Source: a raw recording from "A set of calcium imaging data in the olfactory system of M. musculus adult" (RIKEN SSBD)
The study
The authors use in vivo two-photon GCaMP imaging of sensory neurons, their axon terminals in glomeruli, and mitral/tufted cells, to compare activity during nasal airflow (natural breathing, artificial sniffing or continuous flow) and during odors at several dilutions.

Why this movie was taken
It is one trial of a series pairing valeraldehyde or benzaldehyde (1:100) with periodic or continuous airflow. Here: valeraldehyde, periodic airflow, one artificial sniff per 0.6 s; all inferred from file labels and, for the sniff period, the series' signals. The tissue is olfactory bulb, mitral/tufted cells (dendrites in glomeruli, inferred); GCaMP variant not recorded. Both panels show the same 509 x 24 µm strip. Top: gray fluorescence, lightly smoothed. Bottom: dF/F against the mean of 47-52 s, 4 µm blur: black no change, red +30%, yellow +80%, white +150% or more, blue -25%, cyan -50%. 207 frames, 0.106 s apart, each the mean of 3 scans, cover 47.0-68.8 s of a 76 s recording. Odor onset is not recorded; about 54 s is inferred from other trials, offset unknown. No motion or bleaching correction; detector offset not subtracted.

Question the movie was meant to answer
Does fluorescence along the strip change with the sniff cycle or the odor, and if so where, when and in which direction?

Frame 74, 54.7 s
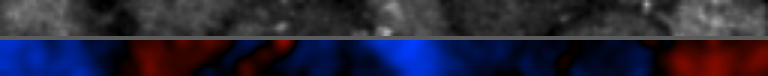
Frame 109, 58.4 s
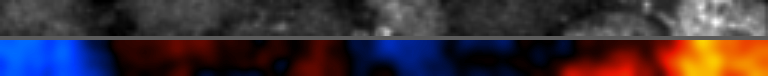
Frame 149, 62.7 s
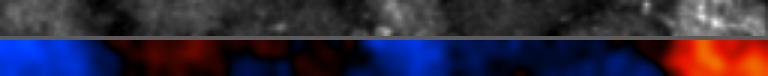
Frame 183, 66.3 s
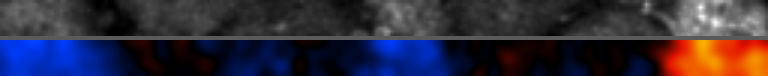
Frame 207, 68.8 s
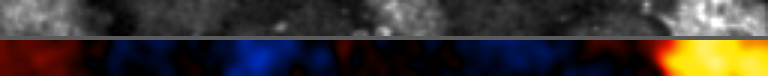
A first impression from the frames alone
The after-response builds over several sniffs and exceeds the odor-period response before slowly easing. Seen: after the silent gap the first pulse is the weakest (about 65% at 61.6-61.7 s), the next reaches about 95%, and in the kymograph peaks grow until roughly 64-65 s and then ease slightly, to about 90% at the end. Odor-period pulses peaked at about 80%. Inference: residual odor that simply washes out should give its largest response first, so a build-up suggests recruitment, recovery from offset inhibition, facilitation of airflow-driven input, or delayed odor re-release from mucus or tubing. Calcium carry-over between sniffs could account for part of the build-up, but troughs of 20-30% are too small to explain all of it. The earlier notes call it an after-response but do not treat its rising envelope as a clue to mechanism.

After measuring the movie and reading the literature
After an odor, one glomerulus rebuilds its response
When valeraldehyde apparently ends, one smell-processing unit in the mouse brain almost misses a sniff, then responds over a few sniffs to a level somewhat above its late odor response, in both trials with that odor and sniff-like airflow; what drives this is untested.

The cause is untested: neither odor at the nose nor receptor axons were recorded, and no sniff was omitted. What follows is one glomerulus in one field.

The movie shows mitral/tufted signals while air is drawn through the nose every 0.6 s and valeraldehyde is applied. The right-hand glomerulus follows each odor sniff with peaks of 0.70-0.86. Just after inferred odor offset it nearly skips a sniff (0.04), then reaches 0.67, 0.96, 1.00, 1.01 and 1.06, and eases. The left neighbor keeps following the air, so airflow did not stop. Averaging three scans into 0.106 s frames can vary a constant peak by 0.12-0.13, and drift is tiny, so the build-up is not made by processing, though which later sniff is highest is uncertain.

Build-up occurs in 5 of 6 movies: all four periodic trials and, without pulses, continuous valeraldehyde; it is missing with continuous benzaldehyde. Exceeding the late odor response is narrower, 2 of 6, both valeraldehyde periodic (mean peaks 1.00 vs 0.83 and 0.84 vs 0.67). With benzaldehyde it stays well below (about 1.0 vs 1.75).

What grows is mainly the floor between sniffs. The trough-to-peak rise is full by the 61.6 s sniff and does not grow afterwards in 39 or 40. Under continuous airflow the glomerulus dips at the same time and climbs smoothly, with a similar half-rise but reaching its maximum earlier. Successive airflow pulses are therefore unlikely to be required. Calcium carry-over is too small: isolated transients in a neighboring patch keep only 6% after one sniff and predict 0.72-0.79, not 1.06. There the first reader was right.

Odor advances the glomerulus by about 110 ms relative to its neighbor; afterwards it returns to within about 20 ms of it in both valeraldehyde trials, and part of the way in both benzaldehyde trials. A benzaldehyde patch instead takes a post-odor phase unlike either clean air or odor, so this is not general.

I favor brief suppression whose relaxation uncovers a lasting drive. Against it, continuous benzaldehyde dips without rebuilding. Faster decline under continuous flow fits washout of residual odor, and mitral/tufted glomeruli often respond more at lower concentration, so the first reader's premise that washout must be largest first is unsafe. Rebound and late tubing release remain possible.

The nearest work opened, on post-odor glomerular activity in mice, reports persistent, inverted OFF responses. Left as new, in the passages I read, are the sniff-by-sniff sequence and phase shift in one glomerulus. The probable source paper was not open, so it may already show this.

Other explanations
1. Residual odor falling through a concentration optimum, without separate suppression; about 22%. For: faster decline under continuous flow (0.41 to 0.13, against 0.70 to 0.59 in 39), and almost no after-response in 33; non-monotonic mitral/tufted glomeruli are common; later timing could mean weaker odor (inference). Against: does not itself predict a nearly missed sniff or the sub-baseline level in 38.
2. Circuit or cell rebound amplifying clean-air input; about 16%. For: timing moves back toward the clean-air phase in 4 of 4 periodic trials, while neighbors C and L lie below baseline in 39 and 40. Against: the return is incomplete (about 20 ms short); tonic rise without pulses in 38; none in 33; the benzaldehyde patch x620 has post-odor timing (+231, +238 ms) unlike clean air (-14, -55 ms).
3. Delayed release from tubing; about 10%. No stimulus trace. Against: valeraldehyde-responsive x620 and C do not reactivate in 39 or 40, though they may be less sensitive.
4. Calcium carry-over alone; about 1%. Nine isolated transients in a neighboring patch decay with median tau 0.20 s, leaving 6% (at most 12%) at one sniff later; this predicts plateaus of 0.72-0.79 against 1.06 (39) and 0.53-0.59 against 0.88 (40). Caveat: another patch and linear calcium assumed.
5. Facilitation or recruitment per airflow pulse; about 1%. Against: flat rise per sniff in 39 and 40; build-up without pulses in 38. Caveat: drive per sniff after deconvolution does rise.

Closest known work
Nearest opened: PMC13066794 (passages): mouse glomerular imaging; odor OFF responses persist and are anticorrelated with ON, with PID-checked offset. Same: glomerulus-specific activity and suppression after odor. Left as new: the same glomerulus is ON, nearly silent for one sniff, then active again, resolved by sniff, with a phase shift; the passages read do not show that.
PMC6597857 (passages): artificial inhalation; small transients just after odor attributed to incomplete clearance. Differs: not described as building.
PMC8059884 (passages): glutamate onto mitral/tufted dendrites, including increases that return slowly after offset. It cites Patterson et al. 2013 on odor afterimages (PMC3761593; attempted in a check, not open) and Matsumoto et al. 2009 on persistent mitral discharge; neither read, and either may narrow the novelty.
PMC11908152 (passages): non-monotonic concentration responses; basis of rival 1.
PMC3578271 (passages): OFF responses in 2% of responding glomeruli; no sniff-resolved build-up in the passages.
PMC13116878 (passages): airflow shapes basal glomerular activity.
PMC5719977 (opened): no match for offset or rebound words.

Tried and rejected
Drift, duplicated frames and saturation as the cause: rejected. Frame sampling as the cause: a constant response would vary by only 0.12-0.13, too little for the build-up, but enough to make the exact peak sniff uncertain. Carry-over alone: rejected with isolated transients. Repeated-pulse facilitation: disfavored. Different region recruited after odor: odor and after maps correlate 0.93 (39) and 0.89 (40), like odor halves (0.92), so no support; 0.76 and 0.60 in 38, lower than its odor halves (0.96), where the response is also weaker. A script failed halfway on a wrong file name and was rerun.

